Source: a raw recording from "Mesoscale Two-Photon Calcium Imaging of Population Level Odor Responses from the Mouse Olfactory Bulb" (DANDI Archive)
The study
The authors image the glomerular layer on the dorsal surface of both olfactory bulbs in awake, head-fixed Thy1-GCaMP6f mice on a running wheel, and ask how odours are represented across the population of glomeruli, during an odour and after it ends.

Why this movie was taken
It is one trial of many, in a collection where odours were repeated in blocks, singly or as sequential pairs. This female received acetophenone at 9.8-14.8 s, then methyl salicylate at 15.8-20.9 s, the tenth presentation of each in the session. The wheel was nearly still until about 21 s, turned mainly at 24-36 s, and was still from about 39 s. Top: GCaMP6f fluorescence (brighter when calcium rises). Bottom: dF/F against the mean before the first odour (dark grey none, white rise, black fall; -19% to +64%). Three two-photon mesoscope fields are stitched; black margins were not scanned. Pixels are 5 µm; each frame averages 7 raw frames, about 0.43 s, so faster events are blurred. The clip lasts about 60 s. Motion and bleaching are uncorrected, so tissue movement can also alter the bottom panel. Orientation may be rotated or mirrored.

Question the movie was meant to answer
Does fluorescence change during or after either odour, and if so where, when and in which direction?

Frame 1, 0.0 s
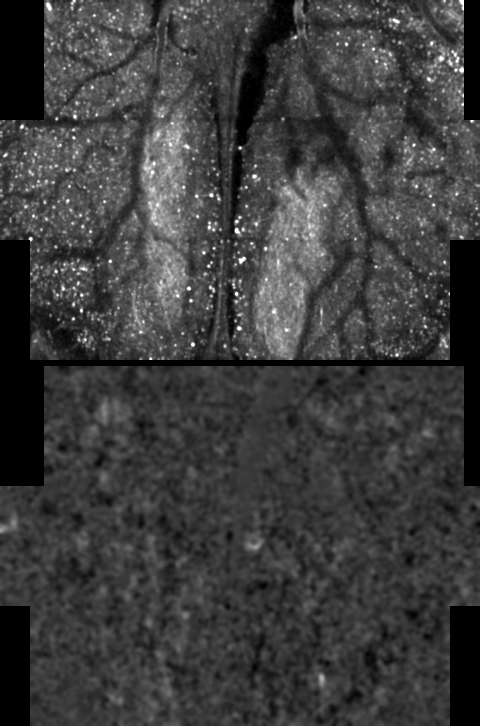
These are the two olfactory bulbs of an awake mouse, lying either side of the dark midline cleft and crossed by surface vessels that show as unlabelled shadows. In the mouse, sensory axons carrying the same odorant receptor converge on a few glomeruli. There they excite the apical dendrites of mitral and tufted cells, while local interneurons inhibit both sensory terminals and output cells. In Thy1-GCaMP6f mice the indicator is mainly in mitral and tufted cells, so it reports calcium in the bulb's output neurons rather than in the sensory axons. The brighter, smoother bands flanking the midline probably hold denser labelled neuropil, perhaps output-neuron dendrites just below the glomeruli where the plane cuts deeper into each domed bulb. The scattered bright puncta may be strongly filled cell bodies or processes; baseline brightness alone does not show activity.

The trial asks which glomeruli acetophenone and then methyl salicylate excite or suppress, and whether activity outlasts the odour.

Nearly ten seconds before the first odour, the bulbs are at rest: dF/F is mostly fine speckle without an organised glomerular pattern. A faint patch of roughly glomerular size in one bulb could be spontaneous or breathing-driven activity. The small ring beside the midline, bright around a darker centre, may be weak local activity too, because the tissue sits where it does in the rest of the baseline.

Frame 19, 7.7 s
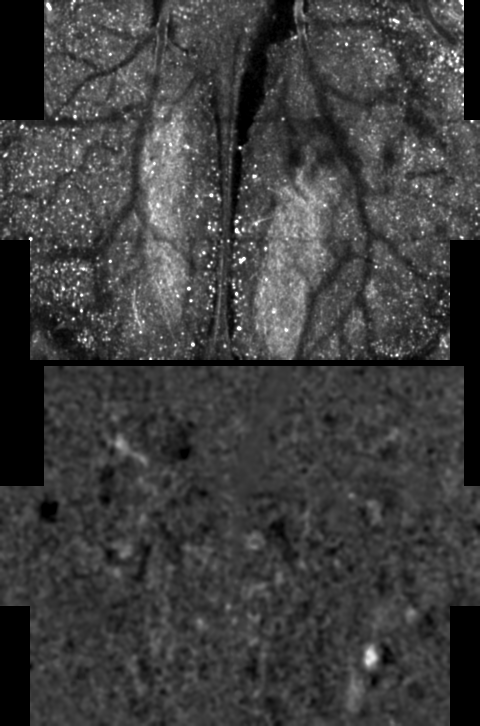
Before any odour arrives, the output neurons are already spontaneously active at scattered sites. Glomerulus-sized patches brighten and fade within one to two seconds. One near the edge of one bulb rises around 1.3 and 6.4 s but is dark at 3.9 and 7.7 s. A patch nearer that bulb's midline side peaks at 3.9 s, and the area is dark by 7.7 s. In the other bulb, a compact spot beside a vessel grows between 6.4 and 7.7 s. The timing is not wholly independent: a second lateral patch brightens with the first at 6.4 s, and the average signal of the two bulbs drifts up and down partly in step by 1-2%. The baseline average includes these bursts, so a dark phase may be a return to quiet rather than active inhibition.

Thin processes also light up intermittently, probably calcium transients in individual dendrites. Breathing-driven sensory input and intrinsic mitral and tufted cell bursting could each contribute, and a shared breath would explain the common drift. The tissue shows no measurable in-plane shift, so displacement does not explain the spots. Any odour response must stand out from this local flicker.

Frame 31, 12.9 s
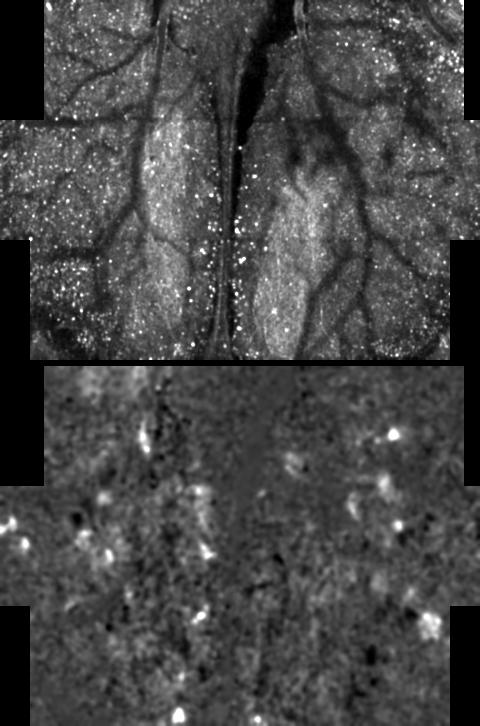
Acetophenone now drives a sparse set of output-neuron sites in both bulbs and lowers activity elsewhere, replacing the local flicker with an organised pattern. The bulbs are quiet at 9.9 s, but by 10.3 s, within about half a second of odour onset, compact roughly glomerular patches brighten along one bulb's lateral edge and midline side and laterally in the other. Most are still bright at 12.9 s, unlike the earlier brief bursts. Other sites join between 10.7 and 12.9 s, so recruitment is staggered, perhaps because weaker receptor input or local circuits bring some glomeruli up later.

A lateral site active at 9.4 s goes dark with the first excited sites at 10.3 s and stays dark to 12.4 s, longer than its pauses before odour. The neuropil bands of both bulbs dim together at 10.7-12.4 s, by about 8 and 5%, while the tissue holds its place and its fine texture. A focus shift would not easily do that, so output-neuron dendrites have probably lost some ongoing activity, through interneuron inhibition or reduced excitatory drive; in other imaging, suppressed output cells usually also received less glutamate [PMC8059884]. At 12.9 s every region brightens briefly, bands included, probably with one strong sniff.

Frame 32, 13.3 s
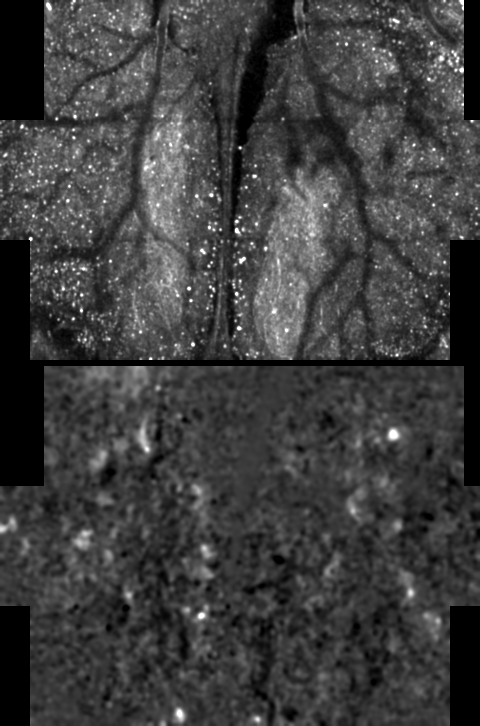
With acetophenone still present, the output-neuron response partly collapses within one frame as the shared brightening at 12.9 s ends, so the drive to these glomeruli is uneven rather than steady. The large lateral patch in one bulb falls from about 50% to 20% dF/F, as it had already done briefly at 12.4 s, and sites along the other bulb's midline side weaken. A few compact sites stay strong, including one far lateral, one beside the midline and one at the caudal or rostral edge of the field, while a small site next to the fading lateral patch brightens.

GCaMP6f decays in a few hundred milliseconds, so a brief fall in firing could produce this. A longer gap between breaths, receptor adaptation or interneuron inhibition could each cause it; breathing is not shown. The neuropil bands fall back below baseline in the same frame without any measurable tissue shift, which fits a shared drop in drive better than a change of focus. The lateral sites that darkened with the odour lighten somewhat around this moment, but remain below baseline on average, so their loss of activity is not over.

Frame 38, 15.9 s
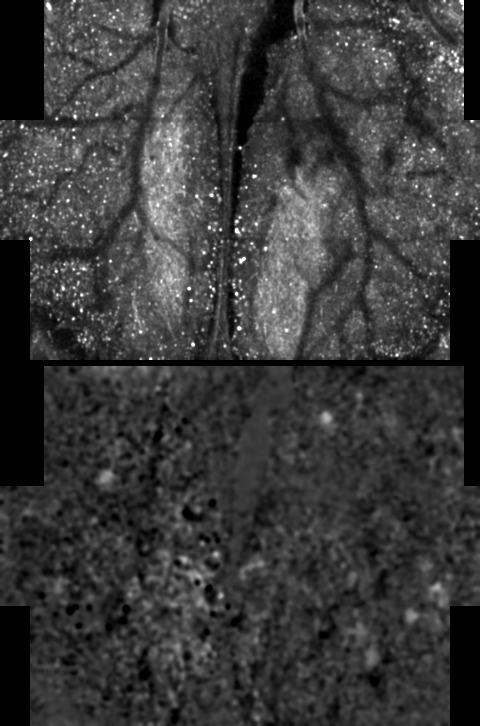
The output neurons stop responding soon after acetophenone ends at 14.8 s. The steadiest compact sites, including a lateral one in one bulb and one beside the midline in the other, stay bright through 15.0 s, fall to about a third by 15.4 s and are near baseline by 15.9 s. The lag matches the half-second delay at onset plus GCaMP6f decay, so these sites show no clear after-response in the short gap.

Before offset, a lateral cluster strengthened at 13.7-14.1 s and a more medial patch flashed at 14.1 s, both fading by 14.6 s. The large lateral patch and another lateral site returned at 15.0 s. This supports uneven drive, perhaps from changing sniffs. The dark lateral patch in the opposite bulb, the one that darkened at odour onset, is dark again from 13.7 to 14.6 s, lightens at 15.0 s and rises above baseline at 15.4 s. Release just as the odour ends suggests odour-linked suppression, whether by inhibition or by loss of excitatory input.

At 15.9 s, methyl salicylate has barely begun. Of a few weak patches, one was already visible at 15.4 s, so spontaneous activity remains likely. Paired dark and bright dots near the midline suggest tissue movement of about half a micrometre rather than suppression.

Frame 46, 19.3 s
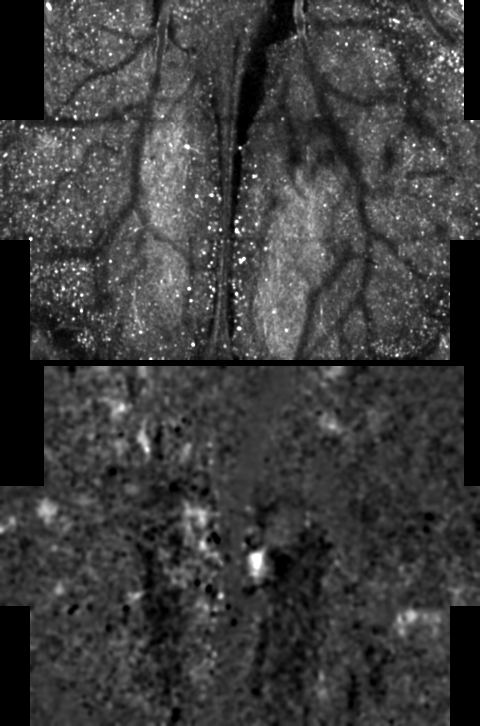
Methyl salicylate now strongly excites one compact group of output-neuron processes, probably a single glomerulus, beside the midline of one bulb. This site is near baseline at 15.9 s and roughly doubles its fluorescence from 16.3 s, so receptor input is still effective on the tenth presentation. It stays on through 19.3 s but is not steady: it swings between about 60 and 125% dF/F and is weakest at 18.0-18.4 s. The display saturates and hides most of this.

Farther lateral in the same bulb, two adjoining ring-like patches develop by 17.1 s and persist. Their dim centres suggest activity around glomerular margins, perhaps in surrounding cell bodies. The opposite bulb has no equally strong partner; a broader midline-side patch there weakens from 17.6 s, is lost at 18.4 s and returns. Its dip with the main site suggests a shared gap in breathing. A lateral site in that bulb switches on at 17.6 s and climbs steadily.

Other changes are brief: one site flashes at 17.6 s, and a lateral site is dark at 18.0 s but bright at 19.3 s, resembling spontaneous bursting. The neuropil bands dim by 4-8% at 16.7-17.1 s and again at 19.3 s with the tissue in place, so the odour probably suppresses ongoing activity in these dendrites too, though less steadily than acetophenone did.

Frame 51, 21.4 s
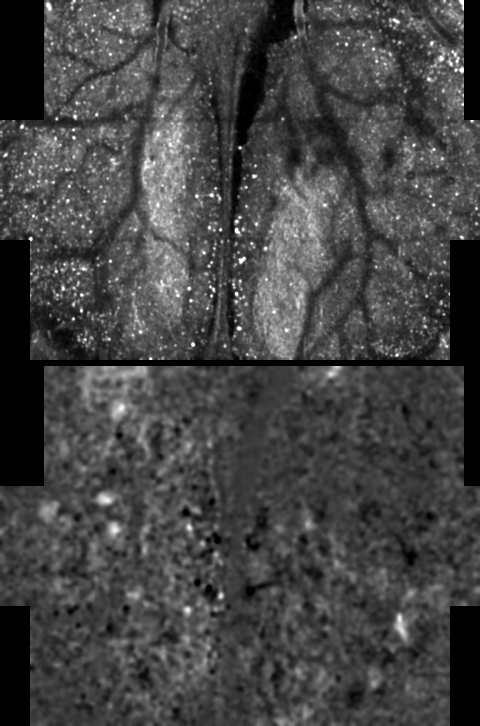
Methyl salicylate's strongest drive ends with the odour: the compact midline-side glomerulus stays bright through 20.6 s, weakens at 21.0 s as the odour goes off at 20.9 s, and is close to baseline by 21.4 s. Loss of receptor input followed by GCaMP6f decay explains this without active suppression. The broader midline patch in the opposite bulb goes too, already nearly lost at 21.0 s.

Not all sites follow the odour. The paired ring-like patches shrink while it is still present, leaving by 20.6 s a narrow focus that is undiminished at 21.4 s, near 45% dF/F, when the main site has collapsed. Two spots near the edge of the field also outlast it. One is the site in the opposite bulb that climbed through the odour to about 70% at 20.6 s; it has now dropped to about a third of that. Half a second is too short to call these after-responses.

At 21.4 s, new compact spots and a broad patch at the field edge appear in one bulb, and the average signal of both bulbs rises by a few per cent, carrying the neuropil bands above baseline. The tissue has not moved, so calcium has probably risen. A delayed off-response is possible, but the wheel starts turning about now, so arousal or changed sniffing could contribute.

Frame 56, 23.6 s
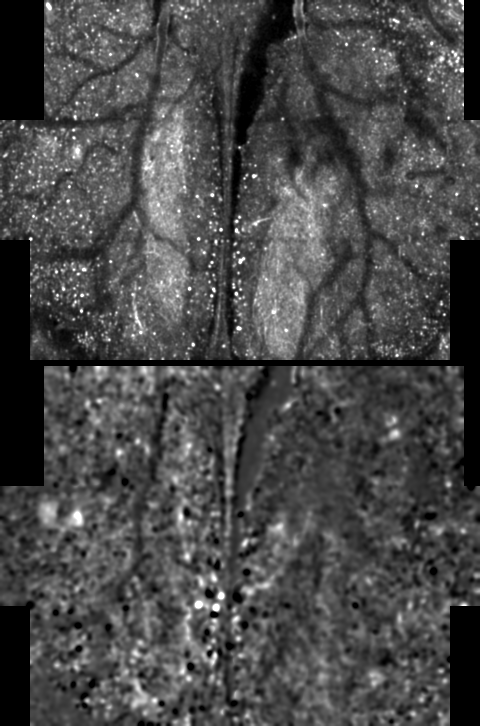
The output neurons return mostly to brief bursting after methyl salicylate, but one odour-driven site keeps firing for a second or two. The narrow focus left from the paired ring-like patches weakens at 21.9 s, is back to its odour-time strength at 22.3 s and falls to about half by 22.7 s, while the main glomerulus stays off. That is too slow for GCaMP6f decay, so it is probably a short after-discharge, though breath-driven firing could produce it. The climbing site in the opposite bulb also keeps a weak tail of about 20%, partly within a raised background. The intense spot at 23.1 s is a separate neighbour, the site beside a vessel that burst before any odour.

The new spots of 21.4 s are mostly gone by 22.3 s. Several patches in the same bulb as the focus flash at 22.3-22.7 s, and two lateral patches in the opposite bulb light up at 23.6 s. The average signal of both bulbs remains raised, and it rose before the brain moved.

The brain shifts from 23.1 s as the animal begins to move. Paired bright and dark dots strengthen along the midline, and the cleft and a vessel gain edges. A filled process beside the midline, a dark streak until 22.3 s, reappears by 23.1 s, so its darkness was probably loss of focus, not suppression.

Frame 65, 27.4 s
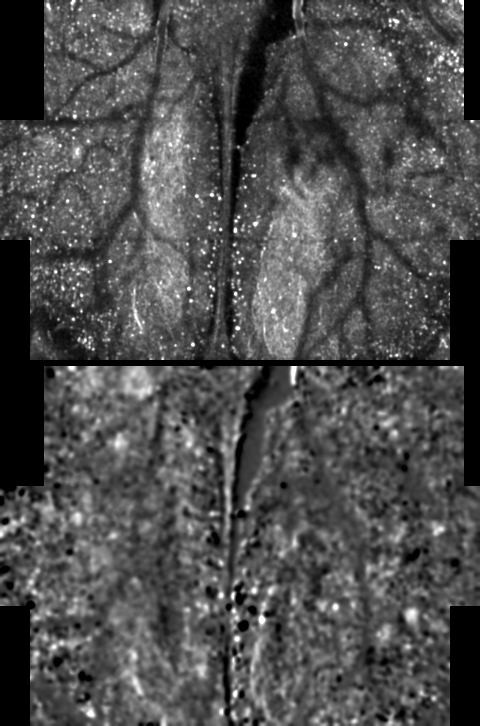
The mouse is now running, and the output neurons keep bursting locally on a raised background, with no steady return of either odour's pattern. The average signal of both bulbs stays about 5% above baseline, highest near one bulb's field edge, while the cleft does not rise. Arousal or faster sniffing could lift calcium broadly; a changed focal plane cannot be excluded, because the tissue has moved.

The two lateral patches lit at 23.6 s weaken from 24.0 s and then flicker, when a different site near the midline neuropil flashes at 24.4-24.9 s. In the opposite bulb, a lateral site that fades by 24.9 s lights again at about 26-27 s, and another lateral patch stands out at 27.4 s. Such recurrence fits intrinsic bursting or breath-driven input.

The midline tissue slides by about 3 µm, mostly at 24.0-24.4 s, and then holds: edges along the cleft sharpen and persist. The filled process beside the midline brightens at 24.0 s, dims, partly returns and is nearly lost at 27.4 s, while one in the other bulb brightens. Focus could explain the first changes, but later ones come with little further movement, so dendritic calcium is also possible and the two cannot be separated cleanly.

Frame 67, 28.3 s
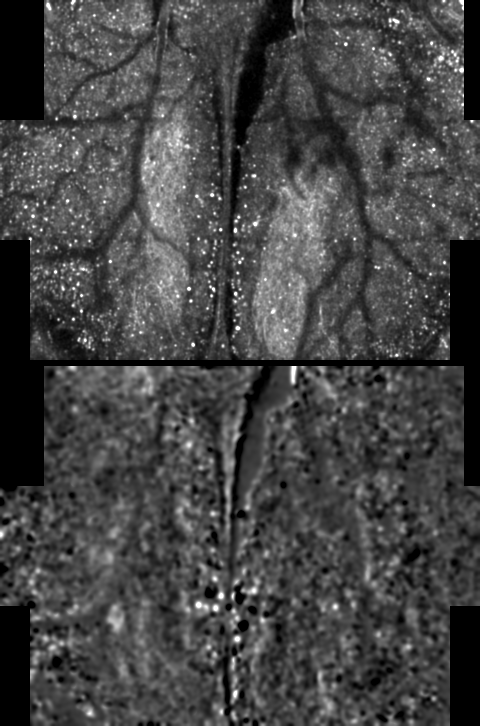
While the mouse runs, the output neurons keep producing brief bursts at separate sites, and nothing resembling either odour's map returns. The lateral patch that lit at 27.4 s in one bulb holds through 27.9 s and is gone at 28.3 s. In the opposite bulb, one spot is lost by 27.9 s, just as another lateral spot strengthens. That one disappears by 28.3 s, when a compact patch, about the size of a glomerulus, appears beside a vessel. These staggered changes fit intrinsic bursting or breath-driven input better than a shared running signal.

The broad field-edge patch weakens despite continued running, but the tissue there stays several per cent above baseline, so a running-related rise has dimmed rather than ended. Diffuse brightness across that bulb falls too, while a filled process that brightened at 27.4 s dims and is nearly lost, and a nearby vessel branch sharpens. The brain makes a small step of about half a micrometre at 27.9 s, so this wider dimming may be a change of plane and cannot be read as inhibition.

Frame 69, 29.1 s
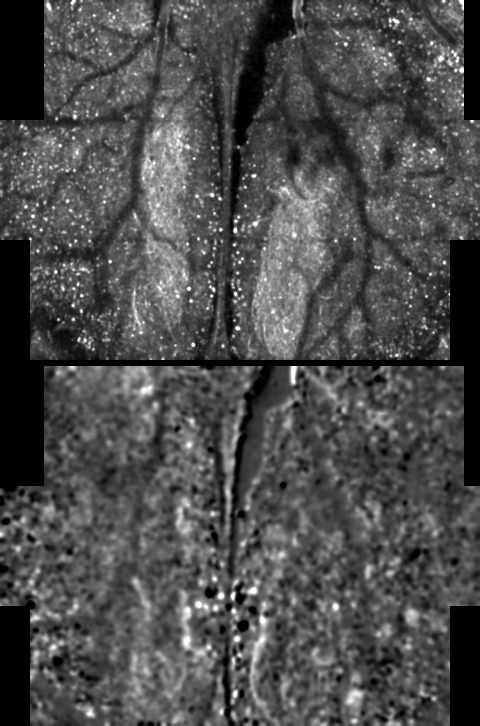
The neuropil of both bulbs brightens together as the mouse runs, to about 12 and 7% above baseline at 29.1 s. Filled processes in one bulb's neuropil band, faint at 28.3 s, reappear at 28.7 s and sharpen by 29.1 s, while a short process in the opposite bulb fades. The midline-side margins of both bands also gain thin bright outlines by 29.1 s. The brain barely moves between these frames and its fine texture is as stable as at rest, so running- or sniff-related calcium in output-neuron dendrites is a good candidate. The plane is still displaced from its starting position, though, and bright margins are where a slight change of depth would show, so some of the outline may be focus.

Local bursting continues beneath this. The compact patch beside a vessel fades by 28.7 s and is gone at 29.1 s, when two patches of about glomerular size stand out in the opposite bulb, one in an island of tissue between vessel branches. Spontaneous or breath-driven activity could explain them. Neither odour's map returns.

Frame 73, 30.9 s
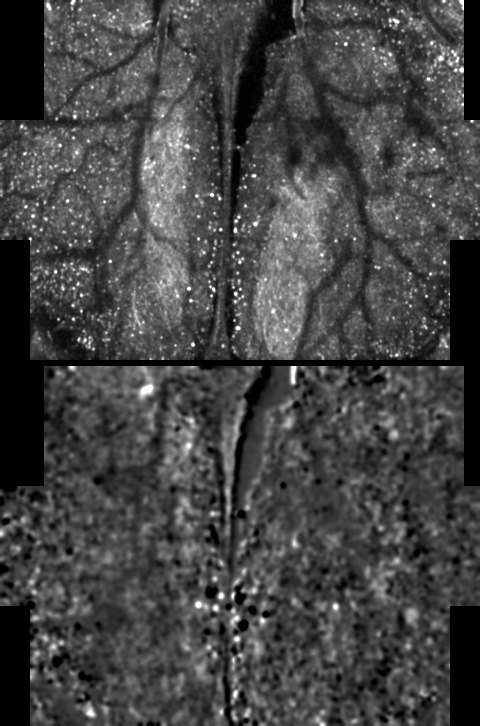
The output neurons keep firing at a few separate sites while the mouse runs, and some bursts now last longer than the usual flash. A compact patch beside a large vessel, near one bulb's field edge, is already visible at 29.1 s and becomes smaller and more intense by 30.4-30.9 s. Of the two patches noted in the opposite bulb, the one between vessel branches fades at 29.6 s, while the more lateral one holds through 30.4 s and then weakens. Another lateral spot flashes at 29.6 s. Different durations suggest local bursting or uneven breath-driven input rather than one running signal.

The bright outlines along both neuropil bands fade; filled processes in one band dim, briefly return at 30.4 s and are nearly lost at 30.9 s. A small step of the tissue, well under a micrometre, accompanies only that last loss, so changing focus may explain it, while the earlier fading could be dendritic calcium falling. The vessel-side patch strengthens as those outlines fade, so it probably includes real activity, though local displacement remains possible. It is too isolated to count as a return of either odour's map.

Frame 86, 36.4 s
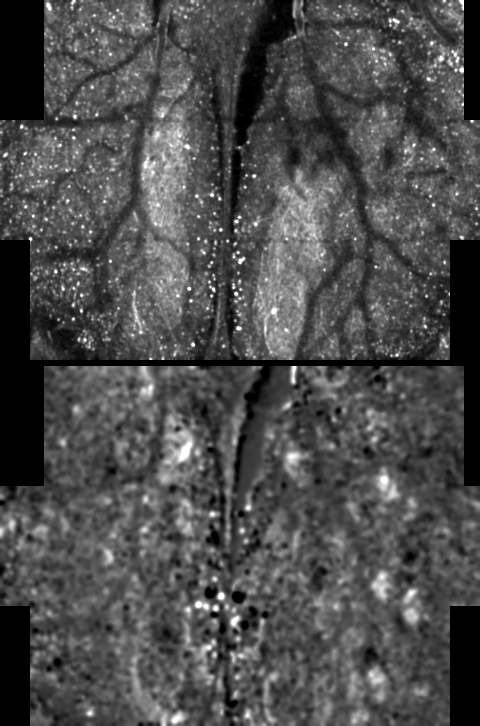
The output neurons move from isolated bursts toward a more widely shared one as the run comes to an end. The vessel-side patch is strongest through 32.6 s and then weakens without going out, staying well above baseline. In the opposite bulb, a lateral site flares at 31.3 and 32.1 s and a neighbour at 32.6 s. A compact patch beside the midline then lights from 33.9 s, becomes the strongest site at 34.7 s and is gone by 35.6 s, too brief for a steady after-response.

At 36.4 s, several lateral glomerulus-sized patches and a midline-side one in that bulb brighten together, with another in the other bulb's midline band. Many had lit weakly or separately seconds earlier, so the same glomeruli are probably re-excited. A strong sniff, or an arousal change as running ends, could synchronise them; breathing is not shown. Filled processes also brighten in both bands, and the brain makes a small step just then, so focus has probably shifted too, but that alone would not easily produce such compact, scattered patches. Fifteen seconds after the odour, this single burst is weak evidence for a delayed odour response.

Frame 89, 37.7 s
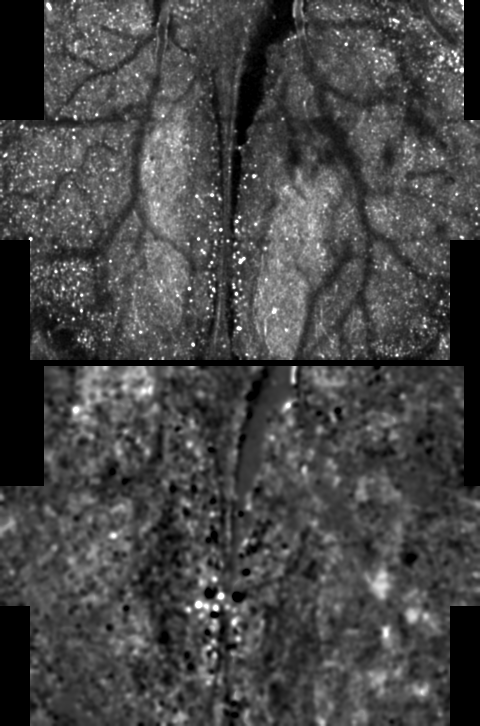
The shared burst breaks up within about a second, and the output neurons go back to firing at separate sites as the run ends. The patch in one bulb's midline band and the midline-side patch opposite fall by about half at 36.9 s and are largely gone by 37.3 s, about as fast as GCaMP6f decay allows. A lateral patch is still bright at 36.9 s and lost by 37.3 s. Farther along that bulb, one lateral patch is still bright at 37.7 s, its neighbour weakens, and a compact spot appears beside them at 37.3 s. This uneven decay fits one shared drive, perhaps a sniff, followed by local bursting, and weakens the case for a delayed odour response.

A dark spot near these sites lasts through 37.3 s and is gone at 37.7 s; it lies where a bursting site sits, so it is probably quiet between bursts.

In the opposite bulb, the broad field-edge patch remains raised as running ends. Elsewhere the raised background collapses: both neuropil bands drop from well above baseline to about baseline by 37.7 s and their filled processes fade, with almost no movement between these frames. Running- or sniff-related excitation has probably ended, rather than the bands being suppressed.

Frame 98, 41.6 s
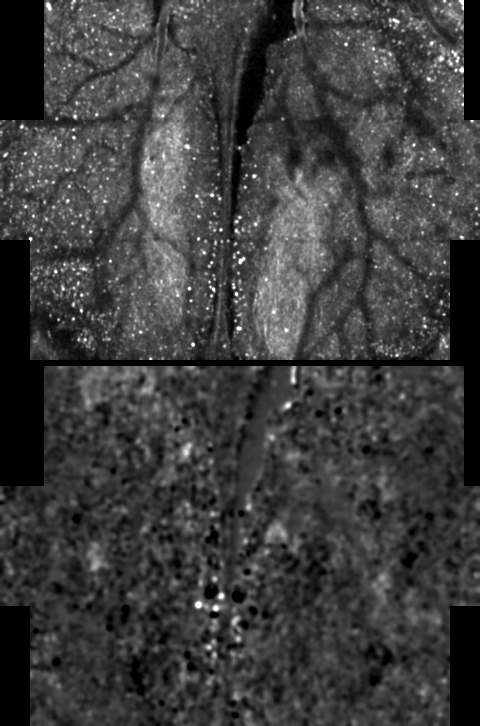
Once the wheel is still, the output neurons keep bursting locally, but more sparsely, and neither odour's map returns. Most lateral patches from the shared burst are gone by 38.6 s, though one holds near its earlier strength. A neighbour that had faded re-ignites at 40.3 s and is weak by 40.7 s. In the opposite bulb, the vessel-side patch that was active through the run peaks once more at 38.6 s within the raised field-edge tissue, then weakens. A midline-side patch there glows at 39.4-40.7 s and fades, while a more lateral patch appears at 40.3 s, weakens and returns at 41.6 s. This recurrence without running fits intrinsic or breath-driven bursting.

Two dark patches in the bulb that had the lateral burst are present at 39.0 s and again at 40.3 and 41.6 s. Interneuron inhibition is possible, but so is quiet below an active baseline.

The darkening over one neuropil band lifts by 39.4 s although the brain does not move measurably, so a brief fall in ongoing dendritic activity is as likely as refocusing. Paired bright and dark dots persist at the midline, so the tissue probably has not settled exactly where it began.

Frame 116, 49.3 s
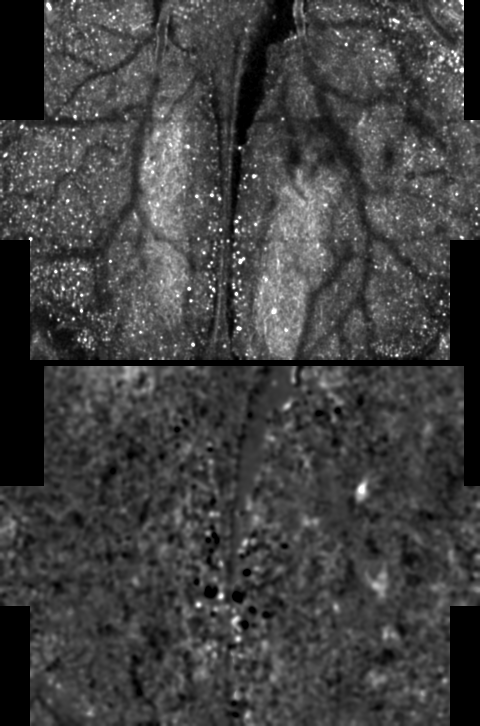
With the mouse at rest, the output neurons keep re-exciting a few of the same sites in both bulbs. In the bulb that carried the lateral shared burst, a midline-side patch, weak at 41.6 s, is strong at 42.8 s, gone at 44.1 s and faintly back at 46.7 s. A lateral patch glows weakly at 41.6, 45.4 and 49.3 s; one neighbour brightens at 42.8 s and a more compact one at 45.4-45.8 s. In the opposite bulb, the patch in the midline band that joined the shared burst fires strongly at 43.3-43.7 s. This recurrence at different times fits intrinsic bursting or breath-driven input. It is not a tonic after-response, and neither odour's map returns almost 30 s after methyl salicylate.

At 49.3 s, a small, intense spot appears lateral to a large vessel. It is smaller than most patches, so it is probably a few dendrites or a cell body.

One dark patch is gone at 42.8 s, returns at 48.0 s and lifts by 49.3 s, which fits intermittent quiet below an active baseline at least as well as inhibition. The midline's paired dots persist, so displacement remains.

